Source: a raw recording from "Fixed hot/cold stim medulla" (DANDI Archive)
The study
The authors image live larval zebrafish while the water flowing past them is warmed and cooled, and ask how neurons of the medulla represent hot and cold.

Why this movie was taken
It is one of many optical planes, recorded one after another, each during its own run of the same temperature sequence. Here: fish 72, 5 days post fertilisation, nac -/-; Elavl3-H2B:GCaMP6s, plane index 6, aimed at the medulla; neighbouring regions may be included. The indicator sits in neuronal nuclei; each small spot is a nucleus, brighter when its neuron is active. One grey panel, 171 frames, each a 6.3 s average, 0-1068 s; 0.893 µm per pixel. Approximate temperatures: 24.8 °C at start; cools 30-79 s to 19.7; warms 79-108 s to 24.8; warms from 139 s, with a slight dip, to 33.0 by about 216 s; near 32 until 314 s; cools to 19.9 by 413 s, then 18.5; warms 499-545 s, near 25 to 629 s; warms to 31.4 by 664 s; cools 737-813 s to 25.7; cools 870-926 s to 19.3; warms 972-1009 s to 27.6; dips to 25.8 at 1053 s, then 28.9. Averaging hides fast events; fine speckle is photon noise. Fixed contrast, no motion or bleaching correction; the focal plane may drift, and the view may be rotated or mirrored.

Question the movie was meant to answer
Does nuclear fluorescence in this plane change with water temperature, and if so in which cells and when?

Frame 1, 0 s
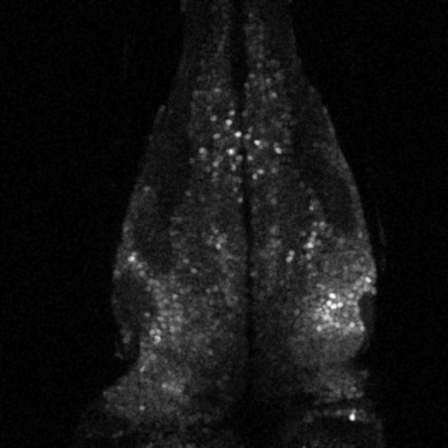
This is the hindbrain of a living 5-day-old zebrafish. It tapers from a broad end, probably rostral, toward the medulla and spinal cord, and the dark midline separates its two halves. Neuronal nuclei carry the calcium indicator, while the dim lateral zones are probably neuropil and fibre tracts, which have few nuclei. From other larval work, trigeminal and somatosensory neurons detect skin temperature through thermosensitive channels and pass it to hindbrain circuits, which transform it into signals for swimming and turning. When neurons fire, calcium enters and reaches the nucleus, so H2B-GCaMP6s reports activity smoothed over seconds. Warming and cooling the water will test whether cells follow heat, cold or the rate of change.

At about 24.8 °C, before the first cooling, the network shows a sparse, uneven baseline. Bright nuclei flank the midline in the caudal medulla, a short lateral chain lies on one side, and a dense group sits at the lateral edge of the broader part. That group is much brighter on one side, perhaps because a tilted plane cuts the two halves at different depths. These cells may be tonically active or simply express more indicator; one frame cannot separate these, nor assign any temperature tuning.

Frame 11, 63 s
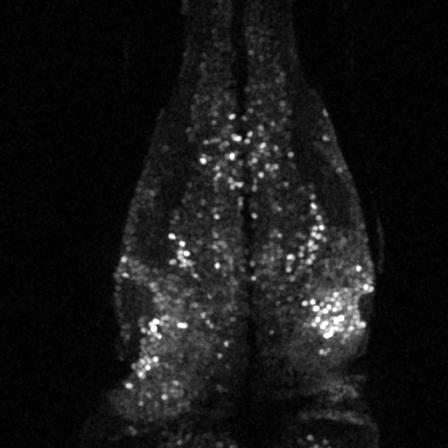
Cooling recruits a selective, bilateral set of hindbrain neurons. From the start of cooling at about 30 s, nuclei in the dense lateral group brighten progressively, and by 63 s many are intense. Smaller clusters on the opposite side follow, clearest by 63 s, while the lateral chains and paramedian medullary nuclei strengthen more gradually. Many intervening nuclei and the caudal-most medulla stay dim, so this is not just a temperature effect on the indicator, though cold could slow its decay.

Probably, cold-sensitive afferents drive the lateral neurons, perhaps a trigeminal relay, and some medullary cells receive or transform that signal. The gradual build-up fits growing recruitment plus slow nuclear calcium accumulation. With water still cooling, absolute cold, cooling rate and arousal cannot be separated.

Before any cooling, hundreds of hindbrain nuclei flash together at 6 s and fade in place over the next two frames. This is probably a spontaneous burst of activity, such as one accompanying a movement. The lateral chain I called one-sided is paired: its partner is visible by 13-19 s. The settling brain also shifts slightly, so 19-25 s is a better baseline than 0 s.

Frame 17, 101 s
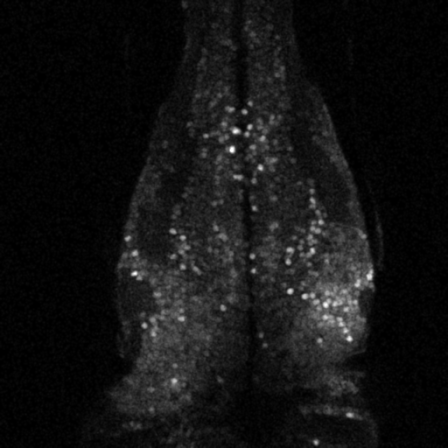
The cold-recruited network is now standing down as the water warms. Activity stays high to about 75 s, as cooling ends. The dense lateral group and the opposite rostrolateral clusters lead the decline and have already dimmed by 82 s. The lateral chains and paramedian medullary nuclei are still near their peak then, and fall from 88 s; all continue to fade through 101 s, most completely on the side with the smaller clusters. The lateral groups' decline starts while the water is still near its coldest, so absolute cold alone explains it poorly. Loss of a cooling-rate signal, adaptation or inhibition by warming could each contribute, and the later fall of the chains and medullary cells fits a position further downstream. Because H2B-GCaMP6s clears slowly, firing probably fell faster than the fluorescence.

Decay is uneven: the larger lateral group and a few nuclei beside the caudal midline remain bright, suggesting residual calcium, persistent firing or high baseline.

The tissue also shifts as warming begins, so the abrupt first drop, the vanished rostrolateral cluster and the newly bright nuclei at the lateral group's medial edge may partly reflect a changed plane. The chains stay recognisable while fading, which supports a real decline, but no warm-activated population can be identified yet.

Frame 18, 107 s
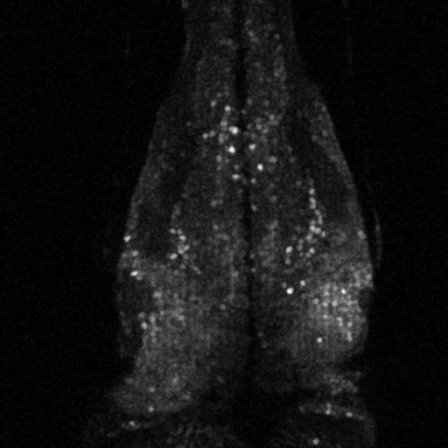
As warming ends near 24.8 °C, the cold-driven activity keeps subsiding and no new population clearly switches on. The dense lateral group dims further, and the row at its medial edge and several nuclei in the paramedian medullary cluster fade within one 6 s frame. H2B-GCaMP6s has a characteristic decay time of about 3.5-4.1 s [PMC8154985], so nuclei that stop firing can lose most of their signal in this time. The fading row gives no support for sustained warm activation.

The lateral chains, a few bright paramedian nuclei and the isolated nucleus medial to the lateral group keep their places, so a large change of plane is unlikely. Slow drift may still add to the losses.

Both chains have not clearly dimmed further. These persisting cells may hold residual calcium, fire tonically or express more indicator. Recovery from cooling is therefore incomplete or has reached a raised baseline.

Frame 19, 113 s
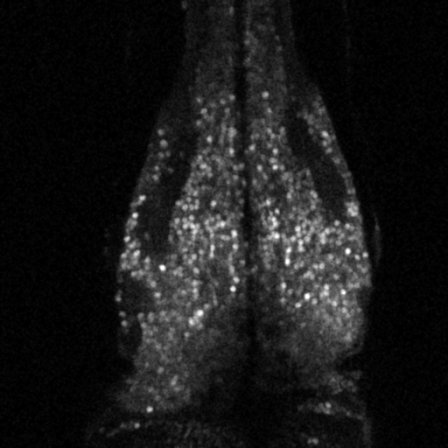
Hundreds of hindbrain neurons now light up together on both sides, from the medulla to the broader hindbrain and along the lateral margins, within one 6 s frame and with the water held near 24.8 °C. This is most likely a hindbrain-wide burst of activity, such as one accompanying a struggle or strong swim, coming a few seconds after warming ended. The movie does not record the tail, so the movement is a guess. Nuclear calcium can rise this broadly in seconds. About six in ten of the nuclei now bright already stood out faintly in the same places one frame earlier, roughly twice the rate expected by chance. Many of the same cells have therefore brightened, and a different layer is not needed to explain most of the gain. The rostral midline zone stays dim, and the caudal-most medulla gains less.

The tissue has also moved a little: bright nuclei of the caudal-most medulla and of the dense lateral group lose their matches, and some nuclei are drawn out along the body axis. The chains are hard to pick out among their newly bright neighbours. Movement could both displace the brain and accompany its activation. If this is a burst, the same nuclei should fade in place over the following frames. At a steady temperature, it gives these cells no warm tuning.

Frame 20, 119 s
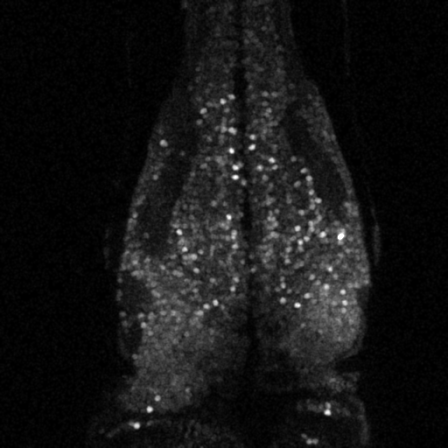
The hindbrain-wide burst is dying away. At a steady 24.8 °C, nine in ten of the nuclei that were bright at 113 s are still recognisable in the same places, but their contrast with the surroundings has fallen by about 40% in one 6 s frame. This is the fade in place predicted for a burst. H2B-GCaMP6s decays over about 3.5-4.1 s [PMC8154985], so calcium clearance is fast enough to explain it. The cells between the midline and the lateral neuropil and along both margins therefore probably fired together for only a few seconds.

A sparse set stays stronger, including paramedian medullary nuclei and the row bordering the neuropil on one side, which resembles the earlier lateral chain. These cells may have fired longer, started from a higher calcium level or express more indicator.

The bright caudal-most and dense-group nuclei of 107 s have not returned, so the small shift that accompanied the burst persists. As the burst came after warming ended and passed without a change in temperature, it fits a movement or arousal event better than a sustained response to warmth.

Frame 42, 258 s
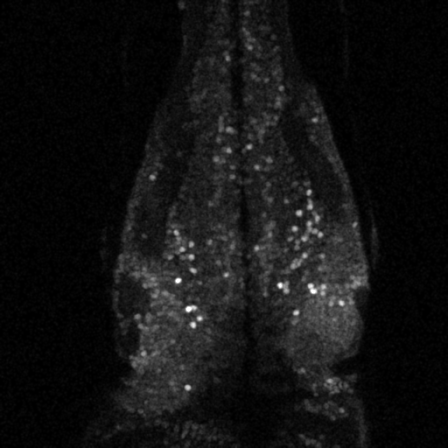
Warming to about 33 °C drives the lateral chains and a small rostral set, with one brief hindbrain-wide burst near the peak. By 144 s the paramedian medullary nuclei have thinned out, and they dim further by 163 s. Both lateral chains stay recognisable, a little weaker at 188 s. Their activity in both cold and heat means they are not simply cold cells: they may follow arousal or motor state, or respond to both extremes.

At 214 s, just before peak warmth, nuclei brighten along the chains, both lateral margins and the medulla while rostral nuclei smear along the body axis. Most keep their places and stay bright at 220 s, then fade through 226-232 s, as calcium from a shared burst would. A heat-evoked struggle is a likely cause, though no behaviour is recorded. The chains outlast it and are still strong at 232-258 s.

A pair of nuclei rostromedial to the chain on the dense group's side appears with warming at 144-163 s and is bright again after the burst. Opposite, a small cluster stands out by 232 s and strengthens to 258 s. These are the first candidates for heat-driven neurons, perhaps premotor, though slow drift could have exposed some of them.

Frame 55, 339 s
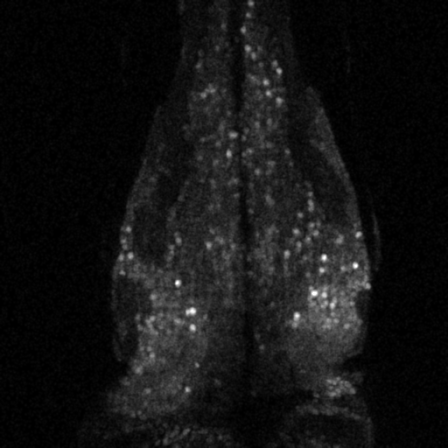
Cooling from the hot plateau is beginning to recruit the dense lateral group again, while the water is probably still near 29 °C. Its core is dim until 314 s and brightens slightly from 327 s; by 339 s a few nuclei stand out, still far below the level reached in the first cooling. The opposite side barely rises. The group responds well above 25 °C, so its cells probably follow falling temperature as well as absolute cold, perhaps through rapidly adapting cold afferents.

The lateral chains behave differently: they peak near 270 s, weaken while heat is held, and fade further once cooling starts, almost completely on one side. Adaptation to heat followed by loss of warm drive would fit.

The clusters rostral to the chains split. The rostromedial pair weakens under held heat and is gone by 339 s, as an adapting warm response would, but other nuclei stay bright into cooling, which weakens my heat-driven reading for those.

Nuclei of the caudal-most medulla, mostly on the dense group's side, brighten from about 327 s and keep their positions through 339 s. This favours cold recruitment there, although slight streaking at 339 s suggests some movement.

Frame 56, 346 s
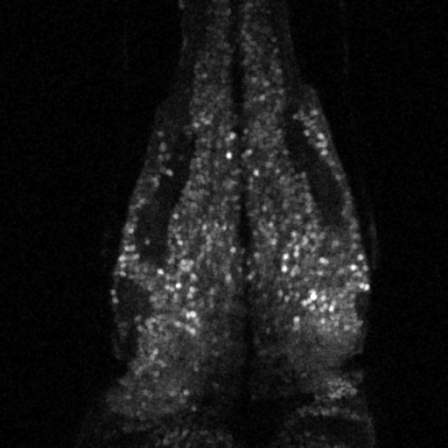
Many hindbrain neurons on both sides flash within one 6 s frame as the water cools through roughly 28 °C. Like the event at 113 s, this is probably a hindbrain-wide burst accompanying movement, and not gradual cold recruitment. About six in ten of the bright nuclei were already faintly visible in place at 339 s, and a pair beside the midline keeps its position, so the hindbrain remains near the same plane. Nuclei along both lateral margins join in, and the surrounding glow makes the neuropil borders look sharper.

The caudal-most medulla does move: the row of bright nuclei there at 339 s disappears all at once. A sideways or vertical bend of the caudal end, as in a struggle, would take them out of view while the rest of the hindbrain is merely blurred. Strong inhibition could also dim them, but less probably so completely. The movie does not record the tail.

The dense lateral group continues to brighten, as do a few nuclei opposite. Its individual nuclei partly change, but the group's persistence keeps a regional response to falling temperature plausible. As the earlier burst came at a steady temperature, this one cannot be assigned cold tuning.

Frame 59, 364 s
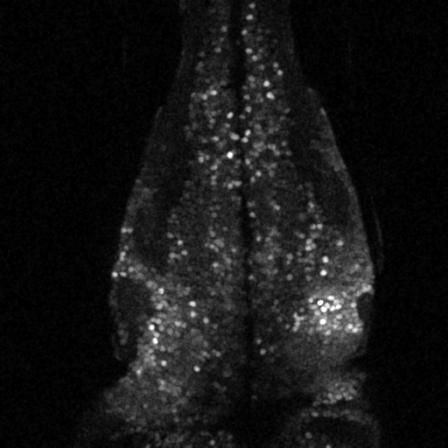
The dense lateral group is becoming strongly active as the water cools toward about 26 °C. Its compact core brightens steadily from 352 to 364 s while the tissue holds fairly still, so one brief movement cannot explain it. Continued cold-sensitive drive fits, with slow nuclear calcium accumulation helping to build the signal.

The burst of 346 s is fading in place. At 352 s about three quarters of its nuclei can still be recognised, with a little over half their contrast, and they dim further at 358 s, as H2B-GCaMP6s should after a few seconds of shared firing. The caudal-most nuclei reappear in the same positions they held at 339 s. This one-frame departure and return fits a brief bend of the caudal end, probably during a movement.

Those caudal nuclei then sharpen and spread on both sides of the midline through 364 s, while the intervening hindbrain becomes sparse. Their gradual gain, which began before the burst, makes cold recruitment of medullary neurons plausible, perhaps as a relay or premotor response, though slow drift could add to it.

Opposite the dense group, rostrolateral nuclei also strengthen. One paramedian nucleus stays bright throughout, including at 346 s, so it may be tonically active or rich in indicator.

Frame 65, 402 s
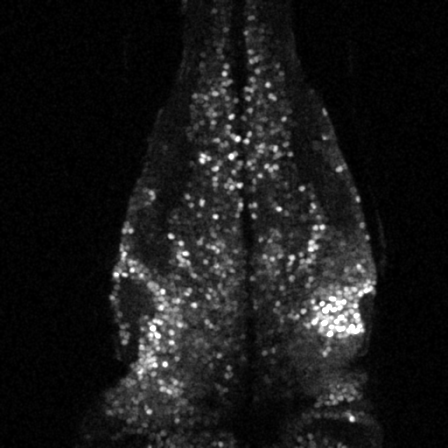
The hindbrain's response to cold is growing on both sides as the water falls from about 25 to 21 °C. The dense lateral group gains intense nuclei progressively from 371 s, especially from 383 s, until they nearly fill its core. Rostrolateral nuclei opposite strengthen more gradually and are strongest at 396-402 s. Many nuclei keep their positions, so drift alone is an unlikely cause. Two bright cells caudal to the group fade in place by 371 s, so cooling does not excite every cell.

If cooling is roughly steady, a pure rate signal should level off. This continued rise therefore suggests that cells also follow absolute cold, which my earlier preference for falling temperature underplayed; slow nuclear calcium accumulation could contribute.

Both lateral chains, which had faded as cooling began, also strengthen from about 383 s. Loss of warm drive cannot be their whole story; responses to both extremes, or arousal, fit better. Paramedian medullary nuclei brighten in place too. The caudal-most medulla dips briefly around 383 s and then jumps by 396 s, with many bright nuclei on both sides at 396-402 s. Cold recruitment therefore reaches along the medulla to its caudal end.

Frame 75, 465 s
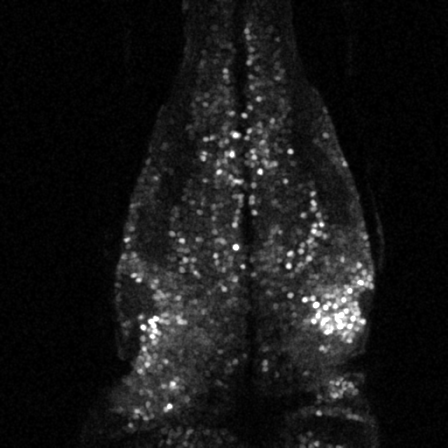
The dense lateral group keeps firing through the cold hold, so it carries a sustained cold signal and not only a response to cooling. Its core peaks around 415 s and has eased only slightly by 465 s, about 50 s after fast cooling ended near 20 °C and far longer than H2B-GCaMP6s clearance should explain. The water does creep down toward 18.5 °C, so a weak rate drive remains possible. This weakens my argument at 101 s against absolute cold, since that drop coincided with tissue movement.

The rest of the network thins unevenly. Opposite rostrolateral nuclei peak at 415 s and decline steadily to about 440 s, shrinking to a small cluster, and many paramedian medullary nuclei dim over the same time. Successive frames match closely throughout, so no sudden shift explains this; phasic, adapting cells fit better, with slow drift contributing. The caudal-most medulla fluctuates but stays well above its level before cooling.

The chain on the dense group's side stays active while its partner weakens, mostly after 440 s. One paramedian nucleus, bright from 433 s and stronger at 465 s, may be late-recruited or newly in focus.

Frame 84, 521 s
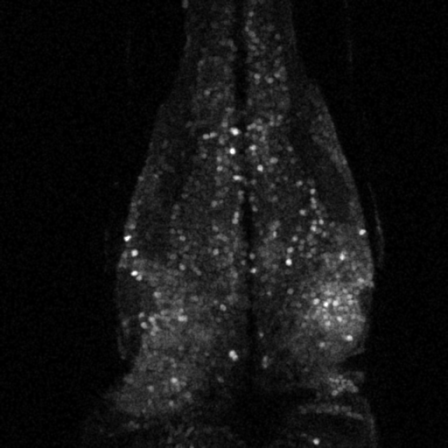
Warming is rapidly shutting down the cold-active hindbrain network. The dense lateral group stays intense through 490 s, dims slightly by 503 s, just after warming begins, and by 515-521 s keeps only a few bright nuclei over a weak glow. The opposite rostrolateral cluster and many medullary nuclei fade too. Midline and chain nuclei remain recognisable with only a slight shift, so lost focus is unlikely to explain it all.

The water is probably still near 21-22 °C, about where this group was intense during cooling. Its activity therefore depends on the direction of change as well as absolute cold, which revives the argument from 101 s. Warming may silence cold afferents or recruit inhibition; slow H2B-GCaMP6s clearance suggests firing fell even faster.

The bright paramedian nucleus of the cold hold vanishes between 503 and 515 s, consistent with cold drive. The remaining chain weakens less, while its medial end stays bright. A rostral paramedian pair, present by 503 s, and a few lateral-margin nuclei strengthen; these are tentative warming-activated candidates, though a small depth change could reveal them.

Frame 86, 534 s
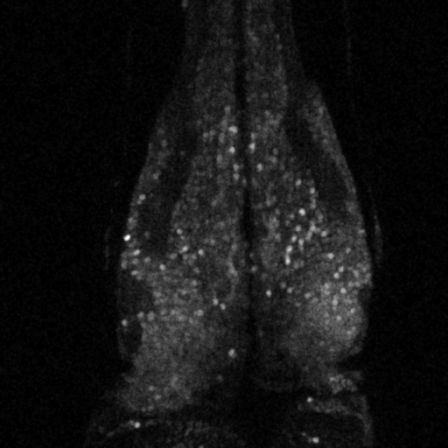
The cold-active network is still standing down as the water nears 24 °C. The dense lateral group loses most of its remaining strong nuclei by 528 s, while the surrounding mosaic barely moves, so this step is probably a real fall in activity. Its lingering glow may be slowly clearing nuclear calcium or baseline indicator.

The lateral-margin cells I proposed as warming-activated do not hold up: most dim by 528 s as warming continues, although one opposite the dense group stays bright. A brief response is possible, but sustained warm drive is not.

At 534 s a new, wider activation may be starting. Both lateral chains brighten, including the medial end that had faded at 528 s, and lateral-margin and other scattered nuclei rise with them. Nuclei in the medulla are blurred along the body axis, so the fish is probably moving within this frame. The blur also weakens the paramedian medullary nuclei and the rostral pair, so their dimming cannot be read as silencing. The chains may be joining a movement or arousal event; a direct response to warming is possible too.

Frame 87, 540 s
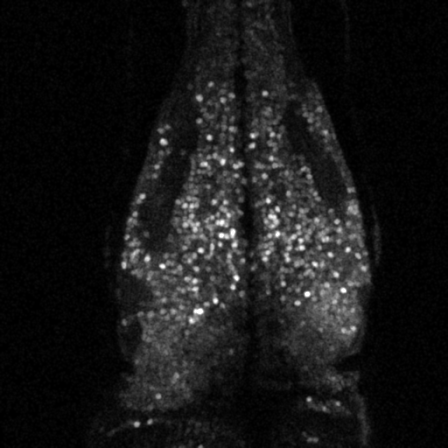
Hundreds of hindbrain neurons light up on both sides within one 6 s frame, as the water nears 25 °C, from the caudal medulla to the level of the chains and along both lateral margins. This is probably a hindbrain-wide burst late in warming, and the blurred, slightly brighter frame at 534 s now looks like its onset. About three quarters of these nuclei were already discernible in the same places at 534 s, so most of the gain comes from cells brightening in place. The chain nuclei persist but are hidden among equally bright neighbours.

The pattern closely repeats that of 113 s, cell for cell in many places, which suggests that one population is recruited each time. Both events came near the end of a rewarming from cold. A struggle or strong swim is the likely cause, with the movement smearing the previous frame, but the tail is not recorded.

The dense group's rostral glow barely changes, so its cold-driven firing shows no clear recovery. As similar bursts also occurred at steady temperature and during cooling, it cannot be assigned simple warm tuning; rewarming may only make such events more likely.

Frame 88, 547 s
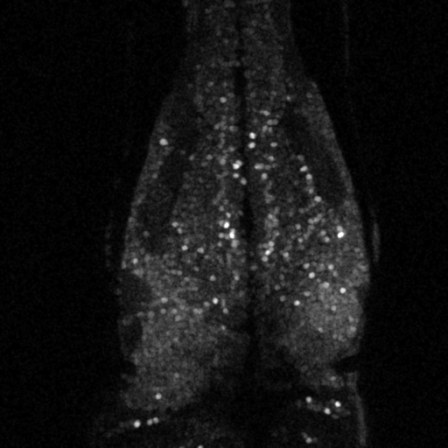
The hindbrain-wide burst of 540 s is fading on both sides as warming ends near 25 °C. More than eight in ten of its nuclei are still recognisable in the same places, but they have lost over half their contrast in one 6 s frame. H2B-GCaMP6s decays over about 3.5-4.1 s [PMC8154985], so clearance after a few seconds of shared firing explains this without a change of depth. The same rise and fade in place followed 113 and 346 s. A movement command or sudden arousal could underlie all three, and would account for the smearing at 534 s and for the brief loss of caudal nuclei at 346 s.

The fade is uneven. Two small paramedian medullary clusters, already bright during the burst, stay strong while most of their neighbours dim, so they may have fired longer or more intensely. A row bordering the neuropil on the dense group's side becomes distinct again as the cells around it fade; it resembles the lateral chain.

The dense group's core stays a diffuse glow with few strong nuclei, so the burst did not revive its cold-driven activity.

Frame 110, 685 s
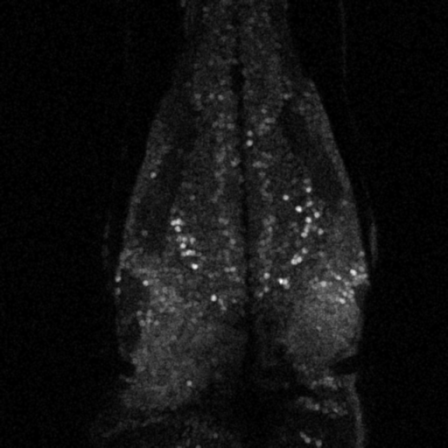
The second warming again engages the lateral chains and a more rostral set of hindbrain neurons. Both chains are recognisable by 572 s at a steady 25 °C, so they do not need a temperature extreme and probably have ongoing activity. As heating begins, both strengthen. A pair rostromedial to the chain on the dense group's side is clear by 635-641 s, then more nuclei on both sides by 660 s, several persisting at 685 s near 31 °C. Their return strengthens the heat-driven reading from 258 s, perhaps as premotor cells.

At 666 s, just as heating ends, the chains, lateral-margin nuclei and scattered cells of the caudal medulla flash together and fade in place by 678 s. This smaller burst probably also accompanies movement or arousal; the chains peak at 672 s and stay bright afterwards.

Caudal paramedian medullary nuclei do the reverse: bright at 572-616 s, they weaken by 641 s and mostly fade by 660 s. Heat may suppress them, but the plane drifts so far from 616 to 660 s that few of the same nuclei remain in view.

The dense group's core partly brightens at 591-616 s without cooling, then fades; only nuclei along its caudolateral edge stay strong, perhaps a separate warm-responsive set.

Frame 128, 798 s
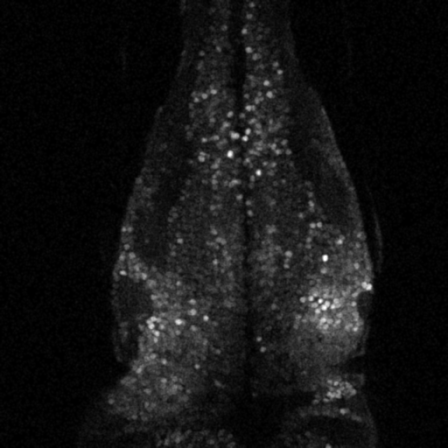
The third cooling is switching the hindbrain from a heat-active to a cold-active pattern. While heat is held, both lateral chains weaken from 704 to 741 s, as adaptation would predict, and then fade further once cooling begins. The rostromedial pair on the dense group's side persists until 741 s and is largely gone by 760-773 s, which supports heat drive. An opposite cluster, however, strengthens by 722 s and outlasts cooling onset, dimming only by 798 s.

The dense group adds a few nuclei by 760-779 s, and its rostral core is clearly bright by 798 s, near 27 °C, though still far below its strength in the coldest water. It was weaker when warming ended near 25 °C, so falling temperature must matter as well as absolute cold. Rostrolateral nuclei opposite follow.

Medullary neurons on both sides brighten over about 40 s, which fits recruitment downstream of cold input and contrasts with the one-frame bursts. As in the previous cooling, this gain reaches the caudal-most medulla, here already above 27 °C. The mosaic also changes, so slow drift may expose some of these cells.

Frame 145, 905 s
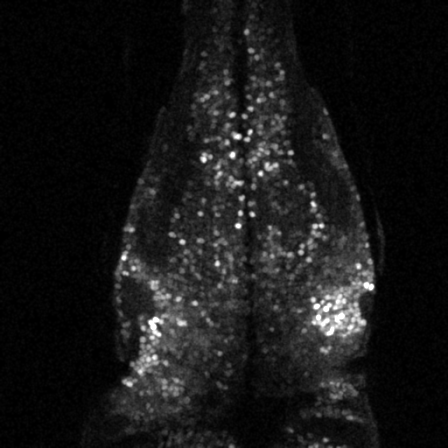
Two bouts of cooling separated by a near-pause show that the cold network adapts and can be driven again. After fast cooling stops at about 25.7 °C, the water drifts only slowly to 24.5 °C, and the dense lateral group loses part of its activity from 817 to 854 s, leaving a few nuclei over a glow, with a bright one at its medial edge. It recovers slightly at 867 s, rises steeply by 886 s, and is intense at 905 s, probably near 21-22 °C. Rostrolateral nuclei opposite follow the same course. Fading while the water still grows slightly colder fits a phasic response to cooling rate, whereas firing persisted at 18-20 °C earlier, so these cells probably combine rate sensitivity with a tonic response to deeper cold.

The caudal-most medulla's gain fades by 817-836 s and returns on both sides by 898-905 s, while some paramedian nuclei persist through the pause. By 905 s, many paramedian and midline nuclei and both chains strengthen. The chain on the dense group's side and several midline nuclei brighten in place, favouring real cold recruitment, though slight refocusing may sharpen others.

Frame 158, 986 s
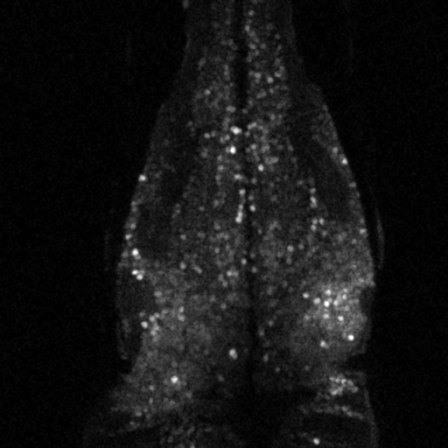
The third warming is rapidly shutting down the cold-active hindbrain network, repeating the response around 521 s. The dense lateral group peaks around 917-930 s as cooling ends near 19 °C and eases to 955 s. It rebounds at 961 s together with a strong, brief rise in the caudal-most medulla, where nuclei more than double their contrast within 20 s and then fall back; this event in steady cold may reflect movement or arousal, as no temperature change explains it. The dense group dims again at 974 s, drops clearly by 980 s as warming starts, and collapses by 986 s to a few nuclei over a diffuse glow. The water is probably still near 21 °C, close to where these cells were intense during cooling, so warming itself must withdraw drive or recruit inhibition.

The chain on the dense group's side fills in by 917-930 s, then weakens, and most medullary nuclei and opposite rostrolateral cells fade by 986 s. A slight shift and smearing contribute, but the midline string and chain remnants persist, favouring a real fall in activity.

Lateral-margin nuclei and a rostral paramedian nucleus again stand out early in warming, reviving a possible brief warming response. However, some margin cells were already bright at 961 s, and displacement could expose others.

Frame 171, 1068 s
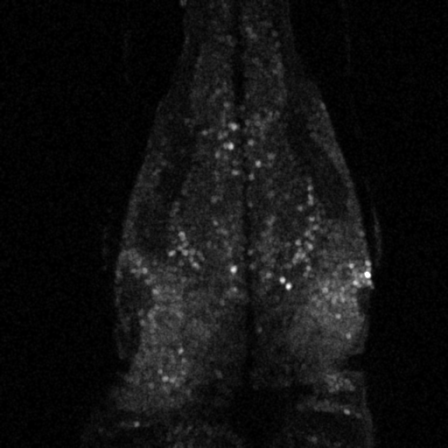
Rewarming is re-engaging a small heat-linked set of hindbrain neurons while the cold network stays quiet. A rostromedial pair on the dense group's side is bright at 999-1011 s as the water warms to 28 °C, fades by 1024 s, is dim or lost through the dip to 25.8 °C, and is bright again at 1062-1068 s. Nuclei along the dense group's caudolateral edge also strengthen, as in the previous heating, and the chain opposite follows. This supports warm drive in these cells, though the plane drifts between these times, which weakens comparisons.

The dense group's core stays mostly a diffuse glow through the dip, apart from one or two nuclei at 1037-1043 s. The dip is about as fast as the third cooling but only some 2 °C deep, and the third cooling had also raised the group very little after the same fall. Recruitment therefore seems to need a larger or longer fall, or colder water, and not only this rate.

A hindbrain-wide burst peaks at 993 s, smeared along the body axis, fades at 999 s as the brain shifts caudorostrally, and is gone by 1005 s. Seven such bursts occurred; four came within about 6 s of the end of a warming and this one during warming, so rewarming may evoke movements. Caudal medullary nuclei remain mostly dim, while several paramedian cells strengthen during the dip, then weaken.

